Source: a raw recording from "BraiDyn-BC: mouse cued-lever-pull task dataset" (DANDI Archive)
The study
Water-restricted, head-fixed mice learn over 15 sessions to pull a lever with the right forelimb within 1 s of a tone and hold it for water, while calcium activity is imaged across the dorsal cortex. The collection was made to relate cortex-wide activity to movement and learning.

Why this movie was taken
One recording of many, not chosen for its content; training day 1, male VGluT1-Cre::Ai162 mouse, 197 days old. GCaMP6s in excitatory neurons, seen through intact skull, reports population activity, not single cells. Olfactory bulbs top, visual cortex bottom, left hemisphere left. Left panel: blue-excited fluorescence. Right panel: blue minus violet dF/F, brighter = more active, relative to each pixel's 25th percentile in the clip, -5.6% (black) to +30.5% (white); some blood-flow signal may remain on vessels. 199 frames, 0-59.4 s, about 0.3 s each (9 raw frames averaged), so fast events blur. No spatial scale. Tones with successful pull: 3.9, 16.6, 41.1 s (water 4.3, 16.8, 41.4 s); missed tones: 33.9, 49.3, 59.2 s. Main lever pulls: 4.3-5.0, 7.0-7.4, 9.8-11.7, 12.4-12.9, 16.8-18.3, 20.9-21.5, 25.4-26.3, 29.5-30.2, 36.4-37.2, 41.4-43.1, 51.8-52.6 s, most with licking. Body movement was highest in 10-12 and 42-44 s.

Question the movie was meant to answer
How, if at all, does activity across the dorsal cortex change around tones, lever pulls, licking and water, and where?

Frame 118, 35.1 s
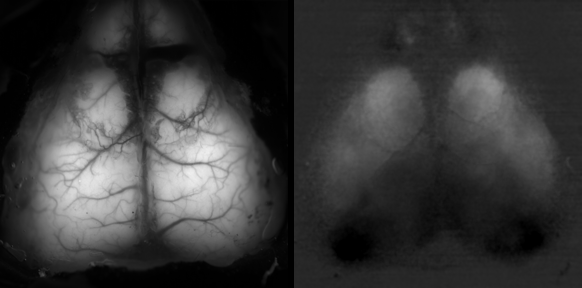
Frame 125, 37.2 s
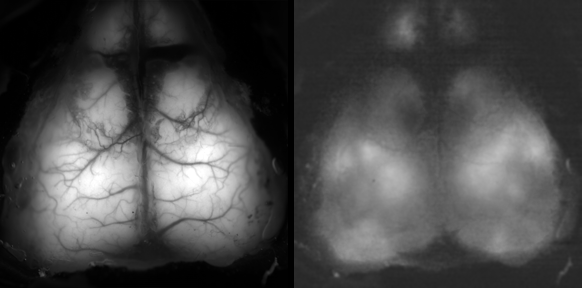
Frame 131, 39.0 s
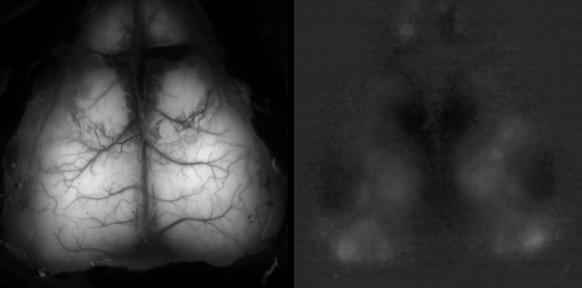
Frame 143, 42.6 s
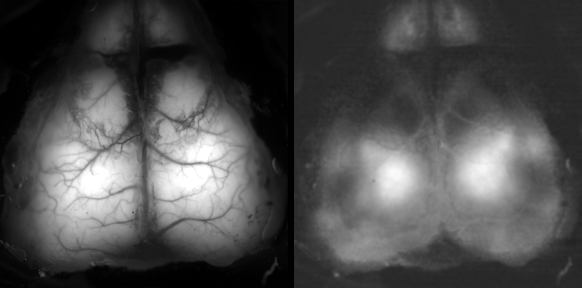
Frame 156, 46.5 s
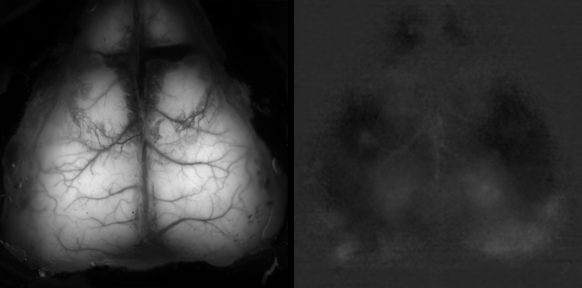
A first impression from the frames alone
Frontal cortex seems to have two activity modes: compact discs with whisker and visual foci, then a long frontal-to-lateral band with deeply low visual cortex. Seen: at 33.9 s compact frontal discs coexist with separate lateral patches and raised visual foci. By 35.1-35.4 s frontal activity is a continuous band into lateral sensorimotor cortex and the outer visual areas are the lowest in the field. The order repeats from 47.4-49.2 s to 50.7 s. Disc-like activity also occurs at 3.3 and 40.5 s. Bands with low visual cortex also occur at 16.8 s and, more weakly, 25.2 s, each close to a pull. Inference: the discs may accompany whisking or alertness and the band a commitment to act or a held posture. If so, pooling both as 'frontal activity' would explain why frontal signal predicts pulls so loosely. No note separates the two.

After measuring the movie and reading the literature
Frontal discs and band: not two clear modes
Front-of-brain activity can look like two round spots or a long band, but in six one-minute clips from four mice the shapes mostly grade into each other as activity spreads around movement, and in the clip where this was noticed a lever pull followed both shapes equally often.

Whisking, pupil, face and posture cannot be tested here, so the proposed meaning of the discs stays open. The proposed meaning of the band, commitment to pull, was tested and failed: in the main clip a pull followed within 1.5 s of 54% of 28 band-like and 52% of 29 disc-like frames (shift p 0.92).

The first reader's pictures are real. At 33.0-33.9 s frontal discs stand beside lateral patches and visual foci; by 35.1 s the tissue between disc and patch has risen from -1 to +6% and visual cortex has fallen from +2 to -5%. Both hemispheres agree, raw blue light agrees and the brain does not move.

The order is partly real. Over six movies, 31 frontal episodes go from disc to band and 2 the other way. Outside pulls the counts are 6 and 4, and with central-cortex activity removed from focal frames 13 and 9. Frontal activity therefore seems to spread as movement begins. The visual drop is not part of it: it accompanies 3 of 8 main disc-to-band steps, and disc and band occur almost equally with low and high visual cortex (14/17/17/15). In three other mice the band goes with higher visual activity.

Two modes are not shown. One Gaussian fits the bridge index best in six of six movies. In focal frames, two clusters beat an autocorrelated null in one of six movies; with globally active frames included they do so in three of six, and more than two clusters sometimes do. So several recurrent patterns are possible, but not specifically these two. Tight modes would have been found; broad ones might not, and 0.3-s averaging with slow GCaMP6s could blur fast switches into intermediates.

Measurements against my reading include one mouse (other5) in which all 11 disc-like frames but 1 of 11 band-like frames preceded a pull, surviving control for central activity. The other five movies do not show it. Factorisation also separates disc from strip in main and other6.

The best account, limited to six clips from four mice, is several partly independent cortical territories whose mixtures make discs and bands, spreading around movement. The source paper already gives secondary motor, sensorimotor and visual areas different pull-aligned time courses. Related work predicts lever pulls region by region (PMC9671502), dissociates frontal from orofacial cortex (PMC8285666), and finds no natural clusters among cortical maps (PMC5328594). What drives each territory is inference.

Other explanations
1. Two truly discrete states, blurred by 0.3 s averaging and GCaMP6s decay. For: vivid extremes; NMF separation in 2/6; k=2 above null in 3/6 (all frontal-dominant frames). Against: 1/6 in focal frames; unimodal index in 6/6; limited power for broad modes. About 11%.
2. Disc = whisking/alertness: untestable without face video. Band = commitment: tested by pull probability; main 0.54 vs 0.52, p 0.92; no movie favours band significantly by shift test (other4 focal 0.70 vs 0.43, p 0.09; other6 0.12 vs 0.20, p 0.84, although its uncorrected rho with time-to-pull was -0.30, p 0.013). About 3%.
3. The reverse, disc precedes the pull. For: other5 11/11 disc vs 1/11 band frames (shift p < 0.01), surviving central-signal control (r -0.48, p 0.04; focal r -0.70, p < 0.01). Against: focal split 7/7 vs 5/7 (p 0.33); absent in the other 5 movies (p 0.30-0.92); several tests over six movies. About 7%.
4. Blood flow, motion or clipping: raw light agrees, shift 0.05 px. About 1%.

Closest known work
Nearest: PMC12307678 (opened, passages; source): same dataset, frontal, sensorimotor and visual areas separate around pulls; no modes tested.
PMC9671502 (opened, passages): widefield before self-initiated lever pulls, LocaNMF areas; somatosensory-limb then motor most informative, visual latest, all areas together best. Differs: decoding, no disc/band shapes.
PMC5328594 (opened, passages): spontaneous motifs; single-spike maps showed no natural clusters. Differs: spike-triggered, no task.
PMC8285666 (opened, passages): frontal and orofacial sensorimotor cortex dissociate before licking; most delay activity ascribed to movement. Differs: trained whisker-delay task.
PMC11136495 (opened, passages): whisking-related activity in most areas; 2-photon.
PMC7179949 (abstract only): LocaNMF regional demixing.
Left as new: only the descriptive disc-to-band order around movement in these clips, which resembles expected spread of movement activity; I did not find that exact description, but the literature search was small.

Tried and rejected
My first reading that the disc-to-band order was absent was wrong and is withdrawn: episode counts show it (31 vs 2), though not outside pulls (6 vs 4). My first explanation of other5's disc-before-pull effect as only focal-versus-global activity is also withdrawn: it survives central control. A k=4 clustering gave main-clip averages much like the reader's two pictures (band with dark visual, n = 33; discs with patches and foci, n = 17), but other2 and other5 paired discs and lateral patches with dark visual cortex. The frontal-dominant selection ends an episode when central or visual activity exceeds the disc, which may itself help make late frames band-like. ROI placement in other movies uses brightness registration (r 0.972-0.998), not an atlas. Averaging 9 frames and slow GCaMP6s could produce intermediate shapes; a one-minute excerpt gives few episodes; the 25th-percentile baseline defines what counts as 'dark'; subtraction is not the cause since raw light agrees.

